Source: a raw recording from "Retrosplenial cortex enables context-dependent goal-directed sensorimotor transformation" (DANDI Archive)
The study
Thirsty head-fixed mice learn to lick for water within 1 s of a 3 ms single-whisker deflection, but only under one of two background noises, which alternate every 20 trials; licking after a 10 ms tone is always rewarded. The authors ask how context changes cortical activity from sensation to movement.

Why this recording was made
It is one of many widefield sessions, here a calcium-insensitive control. Awake mouse PB191, marker GFP (line inferred): brightness changes reflect blood, movement or stray light, not calcium. One panel: left dorsal cortex through the cleared skull, anterior right, lateral up, midline along the bottom; top right corner is outside the brain. Greyscale dF/F minus each pixel's 25th percentile in the clip, -3.0% (black) to +5.3% (white); no haemodynamic, motion or bleaching correction. 200 frames over 29.85 s, each averaging 15 raw frames (0.15 s); 27.8 µm pixels, enlarged 2x; single cells unresolved. Pink noise (whisker rewarded). Whisker deflection 2.9 s (first lick ~3.7 s), tone 14.0 s (~14.8 s), whisker deflection 26.6 s (~27.4 s), all with water; other movements not listed. Approximate positions (x, y, %): whisker S1 (36,42), tongue/jaw M1 (74,52), retrosplenial (43,90).

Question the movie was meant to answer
Without a calcium signal, does brightness change around stimuli and licking, and if so where and when?

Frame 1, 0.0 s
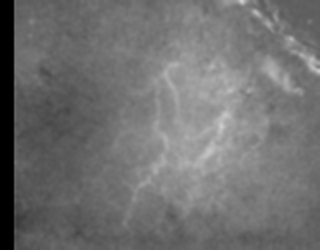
The awake mouse's dorsal cortex is a layer of GFP-expressing cells beneath a branching network of pial vessels. GFP does not sense calcium, so spiking should not directly change its brightness. Haemoglobin, however, absorbs both the excitation and the emitted light: when arterioles dilate and blood volume rises the tissue should darken, and when they narrow it should brighten. In other work, active cortex recruits blood flow about a second after neurons fire, and arousal and movement drive broader vascular changes. The experiment probes how much of such non-calcium signal accompanies a whisker deflection, a tone and rewarded licking.

No listed stimulus has yet occurred, but the vasculature is not at its baseline. Thin branching vessels stand out bright between whisker S1 and tongue/jaw M1, within a diffusely brighter patch of cortex, while posterior and medial cortex stays nearer baseline. These vessels, probably pial arteries, therefore probably hold less blood than in their darker moments later in the clip, as expected if they are relatively constricted. Spontaneous vasomotion or an earlier behaviour could explain this. The sharp flecks along the anterolateral edge of the brain more likely reflect slight displacement or stray light, as may some of the vessel contrast.

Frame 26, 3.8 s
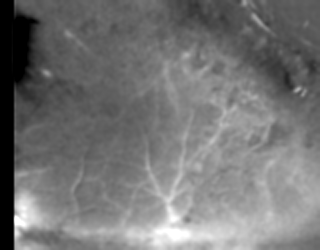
The mouse's veins and midline cortex change abruptly around the whisker deflection, without any calcium sensor to produce it. Until 2.5 s only slow drift is visible: the bright patch fades and the thin lateral vessels wax and wane, consistent with vasomotion. A different tree, whose branches converge on the midline and so are probably veins draining to the sagittal sinus, begins to brighten faintly from 2.7 s, before the deflection. It then steps up by 3.1 s, about 0.2 s after the deflection and before the first lick. Midline cortex, including retrosplenial, brightens too, and whisker S1 shows no focal response.

Stimulus-evoked dilation is normally slower and would darken tissue. More likely, the mouse braced or moved as it reacted, and a pressure change squeezed blood from the veins: their branches brighten along both edges alike, unlike a sideways shift. In other awake mice, locomotion onset likewise lowers blood in midline draining veins before cortical vessels fill (PMC11931294). The faint early rise suggests that part of this was already under way. By 3.3 s, about 0.4 s before the first lick, the far posterolateral edge blackens, and the anterolateral margin darkens through 3.8 s; changes so sharp and opposite favour displacement or altered light there.

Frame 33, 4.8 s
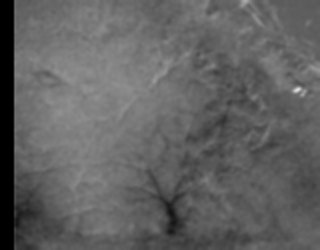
The veins that had brightened around the deflection now reverse, probably refilling with blood. The pattern holds to 4.2 s, then by 4.5 s the posterolateral edge recovers and the midline and its venous trunk lose much of their brightness while finer branches remain faintly bright. The trunk is darker than its surroundings by 4.7 s, and in one step at 4.8 s much of the tree and the posteromedial corner go dark, overshooting rather than just settling. Starting at the draining end suggests pressure in the sagittal sinus backing up into the veins, perhaps as a strain or posture changes during licking, although the brain moving back would also contribute.

Functional hyperaemia could be arriving about 1.1 s after the first lick: patchy darkening near tongue/jaw M1 appears along vessel branches from 4.7–4.8 s, and could be either its first sign or a venous effect. In a calcium recording it could mimic neural suppression. An oblique lateral vessel, possibly an artery, brightens off-centre, mainly along one side, between 4.1 and 4.5 s, so slight brain shift probably mixes with any constriction there. Whisker S1 still shows no focal response.

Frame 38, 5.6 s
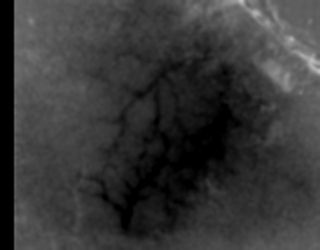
The cortex's arteries now appear to dilate: classic hyperaemia, which the GFP reports as deep darkening. Between 5.0 and 5.1 s the midline venous trunk and posteromedial corner abruptly lose their darkness, suggesting a brief pressure or movement effect. A different tree then darkens steadily. It starts in frontal branches posterior to tongue/jaw M1, at the sites of the patchy darkening already present at 4.8 s, which was therefore probably arterial. It appears along the oblique lateral vessel by 5.1 s, supporting an arterial identity, and fills a more posterior trunk near the midline by 5.3–5.6 s. Tissue between the branches darkens too, and the frontal patch reaches the display's floor, so its true depth is hidden.

At 1.3–1.9 s after the first lick, this fits neurovascular coupling to licking, with dilation perhaps conducted along the arteries, though arousal could contribute. In other awake mice, pial arteries reach their widest 1.3–2 s after a brief whisker stimulus (PMC7481125). Whisker S1 darkens moderately at the flank, without its own focus. In a calcium recording, this could pass for frontal suppression.

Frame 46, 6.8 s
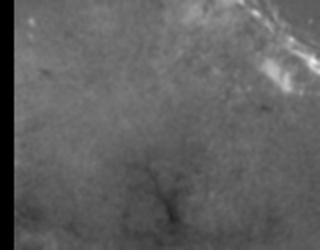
The cortical blood volume peaks and then falls quickly, from the lateral arteries toward the midline. At 5.7 s the darkening spreads to a second, more anterior trunk near the midline, part of the venous tree that brightened at 3.1 s. By 6.0 s the oblique lateral vessel is nearly gone and the frontal patch has thinned to separate branches. The posterior trunk, which joins the lateral branches and darkened with them, has nearly faded by 6.8 s, leaving the anterior venous trunk still clearly dark.

Arterioles probably re-constricted first, while the vein kept its extra blood longest, as expected of a vessel carrying it toward the sagittal sinus. The posterior trunk behaves as an artery and may be a branch of the anterior cerebral artery, which also emerges near the midline; its later fading could mean that dilation lasted longer there. Most of the loss takes under a second, which is fast for hyperaemia, so sympathetic constriction or a movement-related pressure change may have helped. Frontal tissue and the whisker S1 flank return to about baseline together, so in a calcium recording this could resemble a rebound from suppression.

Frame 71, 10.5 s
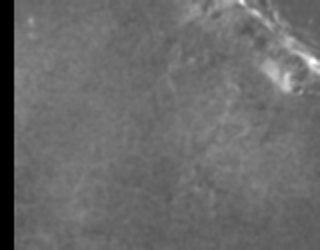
The mouse's vasculature repeats much of the earlier whisker-trial sequence with no listed stimulus, which strengthens the case that movement or arousal, rather than whisker input, drove it. The midline venous trunk stays engorged through 7.8 s and loses its darkness by 8.0 s, as thin frontal branches brighten. By 8.2 s the tree converging on that same trunk is bright, supporting its venous identity, while midline cortex brightens and the anterolateral margin begins to darken, much as at 3.1–3.8 s. The posterolateral edge does not blacken this time. The mouse probably moved, expelling venous blood and shifting the brain.

The veins fade from 8.7 s, and by 9.3 s the oblique lateral vessel brightens with its branches. It is probably a middle cerebral artery branch constricting, perhaps through sympathetic tone, with some brain shift mixed in, and fades by 10.5 s. Only faint medial frontal darkening follows, so the deep hyperaemia after reward may have needed sustained licking. Whisker S1 shows no focus.

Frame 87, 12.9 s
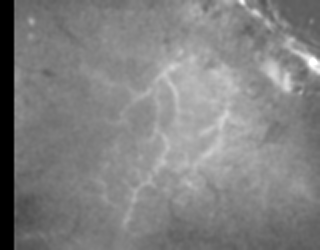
The cortex's pial arteries appear to constrict slowly, about a second before the tone. From 10.9 s, with a lull near 11.5 s, the oblique lateral vessel, its branches and a frontal vessel posterior to tongue/jaw M1 gradually brighten, while posterior cortex darkens slightly until 12.4 s. Thin vessels whose diameters drift together over one to two seconds fit vasomotion or sympathetic tone, and the pattern resembles the opening frame.

A faster step follows. Between 12.4 and 12.9 s tissue across much of lateral and frontal cortex brightens with the vessels, while the posteromedial corner stays dark. Blood may be leaving the tissue as arousal or movement changes, though a light change or brain shift could contribute. The posterior trunk near the midline brightens in step with the lateral tree, supporting its reading as an artery. Whisker S1 brightens with its surroundings, so a calcium recording could show false pre-tone activation.

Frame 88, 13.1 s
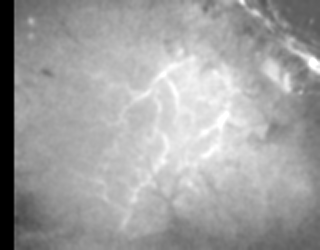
The cortex loses blood abruptly, about 0.9 s before the tone, so neither the tone nor licking for its reward can be the cause. The slow constriction pattern intensifies in one step of about 0.15 s: the oblique lateral artery, its branches and the frontal vessel posterior to tongue/jaw M1 brighten strongly, and tissue from lateral to frontal cortex brightens too. The branch reaching almost to the midline rises with the lateral tree, further supporting an artery.

By contrast, a dark tree converging toward the midline stands out medial to the frontal vessel, and the midline and posteromedial corner stay dark. These are probably veins still holding blood, unlike the venous emptying at 3.1 s. Smooth muscle rarely constricts this fast, so a movement-related pressure change probably adds to sympathetic constriction. The area outside the brain and the anterolateral flecks barely change, arguing against altered illumination or a large shift. Whisker S1 brightens without its own focus.

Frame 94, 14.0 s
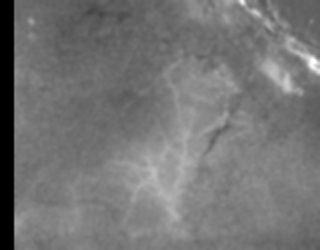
The cortex's blood returns to the arterial side while its veins empty, all before the tone could act. From 13.2 s the oblique lateral artery, its branches and the surrounding tissue lose brightness, so they are probably refilling as the brief constriction relaxes. The tree converging on the midline, dark at 13.1 s, brightens by 13.5 s, peaks along its trunk at 13.7 s and is fading by 14.0 s. This supports its venous identity and repeats the earlier venous emptying, but here it follows arterial brightening instead of preceding it. Reduced inflow reaching the veins late, or expanding arteries and a movement-related pressure change squeezing them, could explain that order.

The frontal vessel now has a dark line beside its bright branch, and the anterolateral patch changes shape from 13.5 s, so slight brain displacement probably contributes. Whisker S1 darkens within a broad lateral and posterior decline already underway before tone onset; in a calcium recording, this could contaminate the pre-tone baseline.

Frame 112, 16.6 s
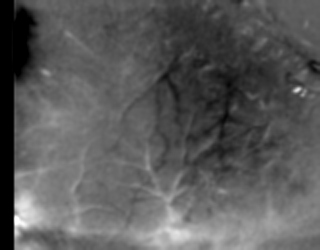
The cortex repeats the whisker-trial sequence after a tone, so the response probably belongs to reacting and licking rather than to whisker input. By 14.4 s, before the first lick, the veins converging on the midline and the midline cortex brighten, while paired bright and dark vessel edges show that the brain also shifted. The mouse probably moved on hearing the tone, expelling venous blood. The posterolateral edge blackens abruptly by 14.6 s, about 0.25 s before the first lick, clears by 16.2 s and partly returns; this is too sharp for blood flow and probably reflects a posture change or shadowing as the mouse prepares to lick.

The oblique lateral artery looks brighter by 15.8 s, mostly along one side, so displacement probably contributes more than constriction. Around tongue/jaw M1, tissue starts to lose brightness from about 15.4 s, vessels darken from 16.2 s, and both deepen by 16.6 s, when the artery's branches also turn dark. This delay, about 1.4–1.8 s after licking began, matches the earlier reward and fits arterial dilation through neurovascular coupling, although arousal could contribute. The midline veins stay bright, so drainage has not yet caught up. Whisker S1 shows no focus.

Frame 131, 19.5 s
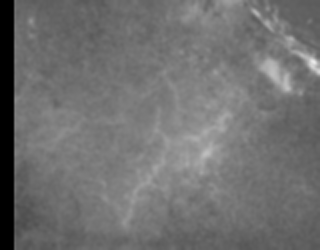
The cortex's post-reward blood surge peaks, then collapses within about 0.4 s. By 17.1 s the oblique lateral artery and its branches are darker and the frontal darkening has widened, while the midline veins lose brightness, consistent with dilation and refilling. By 17.6 s the paired vessel edges and bright venous tree have vanished, the anterolateral margin has switched pattern, and most cortex is near baseline. The mouse probably stopped straining or shifted posture, returning the brain toward its resting position. Because the artery's own contrast collapses with it, faster than smooth muscle usually acts, movement or pressure had probably deepened the earlier darkening.

A smaller dark area around the lateral artery fades more gradually, until about 19 s, as expected of hyperaemia subsiding. The veins show only a faint, brief dark trace near 17.9 s, unlike the lasting engorgement after the first reward.

From 18.6 s the branch near the midline brightens, then joins frontal and lateral branches by 19.5 s. These arteries are probably constricting together, through a post-dilation undershoot or vasomotion; their continuity suggests linked anterior and middle cerebral territories. Whisker S1 shows no focus.

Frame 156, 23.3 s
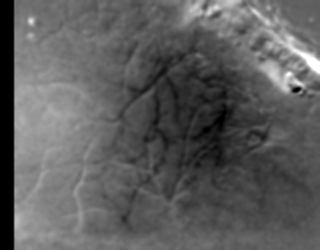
The mouse's cortex runs through the movement-and-blood sequence again with no listed stimulus, this time reaching deep hyperaemia. A brief forerunner comes first: at 19.65 s the midline veins and most tissue brighten in one 0.15 s step, the edge patterns change, and both reverse by 20.1 s, probably a short movement. The constricted arteries then fade slowly. By 21.2 s the veins converging on the midline brighten again, and by 22.1 s so does most tissue. The mouse probably moved, driving out venous blood, while altered patterns along the midline and anterolateral edges show that the brain also shifted.

By 22.6 s the veins fade and frontal tissue starts to darken; by 23.3 s the oblique lateral artery, bright until then, and its branches turn dark. That lag of about 1.5–2 s after onset fits arterial dilation driven by neural activity or arousal, though displacement adds sharp paired edges. The branch reaching almost to the midline goes from bright at 19.5 s to dark now, supporting its arterial identity. Posterior veins and tissue stay bright.

My suggestion that deep hyperaemia needed rewarded licking now looks weak. Unlisted licking remains possible, but the posterolateral edge stays bright here, unlike in both rewarded trials so far. Whisker S1 lies on the dark region's flank, without its own focus.

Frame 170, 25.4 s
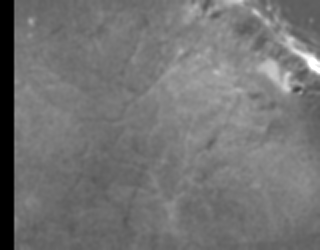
The cortex's hyperaemia peaks, shifts toward the midline and clears about a second before the next whisker deflection. At 23.6 s the oblique lateral artery and frontal vessels are darkest. By 24.0 s they lighten while the trunk reaching almost to the midline blackens along its length, as after the first reward. This trunk joins the lateral branches and was bright with them at 19.5 s, so it is probably an anterior cerebral artery branch dilating later, perhaps by conduction upstream, although venous drainage could give the same order.

The more anterior vein converging on the midline also turns from bright to dark by 24.0 s, consistent with refilling. Sharp paired edges fade over the same period, so returning brain position probably contributes. Darkness falls steeply from 24.3 to 24.6 s and then slowly, until a second step at 25.2 s, when that vein briefly brightens and tissue brightens broadly. A step this fast probably reflects a small movement or pressure change expelling venous blood. By 25.4 s the lateral artery is faintly bright along one side, suggesting slight constriction or shift. Whisker S1 recovers with its surroundings, so a calcium recording here could show a false pre-stimulus rise.

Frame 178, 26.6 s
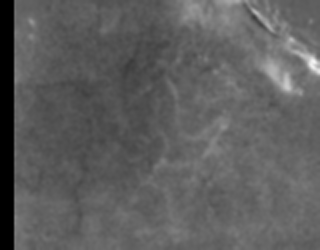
The posterior and lateral cortex gains blood before the whisker deflection. Between 25.4 and 25.5 s the anterolateral edge pattern changes and brightness drops broadly, so the mouse probably moved and shifted the brain slightly. Darkening then builds until 26.1 s over a region that includes whisker S1, rather than the frontal tissue involved before. Part of the oblique lateral artery turns from bright to dark by 25.9 s, suggesting dilation, perhaps through unlisted whisking, arousal or a pressure rise.

By 26.4 s the region is lightening and a posterior vessel toward the midline stands out dark, probably a vein carrying blood away. Thin frontal branches posterior to tongue/jaw M1 brighten by 26.6 s, probably constricting, so territories diverge. The straight borders at 26.6 s are probably compression blocks, not areal limits.

Whisker S1 is still recovering at stimulus onset; in a calcium recording, continued recovery could mimic a whisker response.

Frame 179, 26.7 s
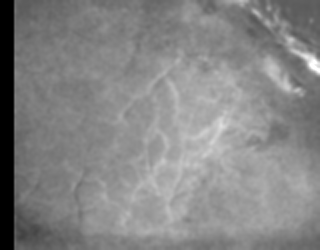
The cortex abruptly loses blood just as the whisker is deflected, too soon for neurovascular coupling and about 0.7 s before the first lick. In one 0.15 s step, the largest of the clip, tissue from posterior to frontal cortex brightens, along with the oblique lateral artery, the frontal vessels and branches reaching almost to the midline. The veins converging on the midline begin to show too; where they cross arteries the two form apparent closed loops, so these loops are not evidence of collaterals.

The mouse probably flinched or braced, with a pressure change emptying vessels faster than smooth muscle could narrow them. Darkening along the midline, posteromedial corner and anterolateral margin, plus a bright edge beside the dark posterior vessel, suggests the brain also shifted. The area outside the brain barely changes, arguing against altered illumination.

The pattern resembles the stimulus-free step at 13.1 s more than the venous brightening at 3.1 s, so it is not whisker-specific. Whisker S1 brightens without its own focus, but in a calcium recording this timing could mimic a sensory response.

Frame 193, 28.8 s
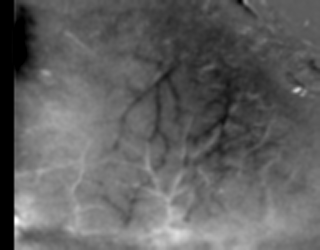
The mouse's cortex runs the movement-then-hyperaemia sequence for a third rewarded trial. By 26.9 s, about 0.3 s after the deflection and before the first lick, the tree converging on the midline is strongly bright, so veins are probably emptying as the mouse moves; altered edge patterns again indicate brain shift. The posterolateral edge blackens by 27.2 s, again before the first lick and too sharply for blood. Tissue dips at that moment, then brightens with the oblique lateral artery to the clip's highest level at 27.9–28.1 s; the artery's brightness is off-centre, so shift contributes.

Arteries then reverse. Frontal vessels darken by 28.5 s, and by 28.8 s, about 1.4 s after the first lick, the lateral artery and its branches are dark. This fits dilation driven by neural activity or arousal.

The veins remain bright, cleanly separating the two trees. The trunk almost reaching the midline darkens with the arteries; the posterior vessel brightens with the veins. A loop with one dark and one bright limb shows an artery overlapping a vein. Whisker S1 shows no focus.

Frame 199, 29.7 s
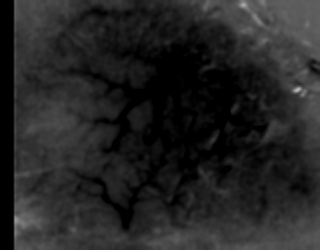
The cortex's arteries keep dilating, giving the deepest hyperaemia so far about 2.3 s after the first lick. From 28.8 to 29.4 s the oblique lateral artery and frontal vessels darken and appear wider, and darkness reaches their finer posterior branches. The trunk near the midline deepens alongside them and appears to join the lateral tree, which supports an anterior cerebral artery branch. This steady build-up fits dilation driven by neural activity or arousal.

A faster component rides on top. The venous tree fades by 29.1 s, flashes bright at 29.6 s as the posterolateral edge blackens, then dims at 29.7 s as that edge begins to clear. Such switching probably reflects licking or straining that changes venous pressure or shifts the brain; the vein brightens along both edges alike, which favours loss of blood over a sideways shift. Arteries stay dark throughout.

At 29.7 s tissue darkens broadly in one step, probably with movement adding to dilation. Whisker S1 is engulfed without its own focus; a calcium recording could show false suppression.

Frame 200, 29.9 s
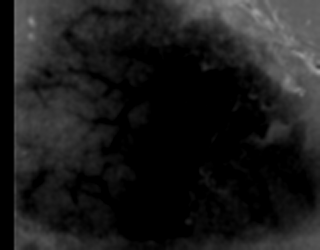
The cortex darkens further in a single 0.15 s step, the clip's deepest darkening, and veins now seem to fill along with the already dilated arteries. The dark region reaches medial cortex: retrosplenial, already dark at 29.7 s, is now at the display's floor, and so is the area where the venous tree converges on the midline. The posteromedial corner, near baseline one step earlier, also darkens strongly. New dark branches appear posteromedially and posterolaterally, while the tissue between posterior vessels changes little.

Smooth muscle cannot relax this fast, so a pressure rise from straining or a posture change probably pushed blood back into the veins on top of the slower hyperaemia. The anterolateral margin brightens and changes pattern, so the brain also shifted. The area outside the brain barely changes, arguing against dimmer illumination.

About a third of the field is at the floor, so the true depth is hidden, and the clip ends before showing whether this lasts. Whisker S1 remains on the flank without its own focus; a calcium recording could show false suppression of frontal and retrosplenial cortex.

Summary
GFP does not sense calcium, so the brightness changes come mainly from haemoglobin absorbing light and from brain movement. A recurring sequence begins with veins converging on the midline brightening within about 0.2–0.4 s of a stimulus, before licking (3.1, 14.4, 26.9 s), although a faint rise preceded the first deflection (2.7 s). The mouse probably moved, squeezing out venous blood and shifting its brain; locomotion empties midline draining veins in other mice (PMC11931294). The posterolateral edge then blackens too sharply for blood, also before the first lick (3.3, 14.6, 27.2 s). The oblique lateral artery, probably a middle cerebral branch, and frontal arteries darken 1.3–2.3 s after first lick (5.1–5.6, 16.2–17.1, 28.5–29.4 s), consistent with dilation driven by neural activity or arousal. After the first reward, a midline vein stayed engorged until 7.8 s. Similar sequences ran without listed stimuli, weakly at 8.2–10.5 s and deeply at 21.2–25.4 s, but without the posterolateral blackening. Between them, arteries brightened slowly (10.9–12.9 s), consistent with vasomotion or sympathetic constriction. Abrupt steps at 13.1, 19.7, 25.2, 26.7 and 29.7–29.9 s were too fast for smooth muscle and probably reflect pressure or movement. The clip ends during the widest darkening.

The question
Yes, but the movie answers only partly. Without a calcium signal, brightness changes around all three stimuli: early along the veins and midline (3.1, 14.4, 26.9 s), then as darkening after licking, centred on frontal and lateral cortex around tongue/jaw M1 (5.6, 16.6, 28.8–29.9 s). Retrosplenial cortex brightens early and reaches the display's floor at 29.9 s. Whisker S1 changes with its surroundings, never as its own focus. A related whisker task with calcium-insensitive tdTomato likewise gave midline and frontal signals but no clear whisker response (PMC8285666). Another session from this mouse repeats the sequence in both rewarded whisker trials and lacks it in the 3 s after a no-stimulus trial began. Still, the stimulus-free sequences (8.2, 21.2–23.3 s) and pre-stimulus changes (2.7, 13.1, 25.5–26.4 s) prevent clean attribution. Three rewarded trials in one clip, without movement tracking, cannot separate stimulus, licking and arousal, or test context.

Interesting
1. Arteries and veins take opposite signs: at 16.6 and 28.8 s dark arteries cross bright veins. Dilation may precede venous filling while movement empties veins, which brighten along both edges alike rather than as shifted pairs. I am fairly sure of two trees, less of the mechanism. Two-wavelength reflectance imaging with motion registration could separate blood volume, oxygenation and displacement.

2. A continuous path from the lateral artery almost to the midline brightens at 0.0 and 19.5 s and darkens with dilation at 23.3–24.0 and 28.8–29.4 s. It could be a collateral linking middle and anterior cerebral territories, as is known in mice (PMC6910253), conducting tone along its wall. The arterial reading is likely; the connection and conduction are tentative, since arteries and veins overlap here. Two-photon angiography and vessel-diameter timing would test both.

3. A deep hyperaemia without a listed stimulus (22.6–24.3 s) suggests that internal state or movement can drive the response. Its missing posterolateral blackening hints at a different movement from that in rewarded trials. I am moderately sure, because unlisted licking is possible. Pupil, face and lick recording, then noradrenergic blockade, could separate arousal from movement.

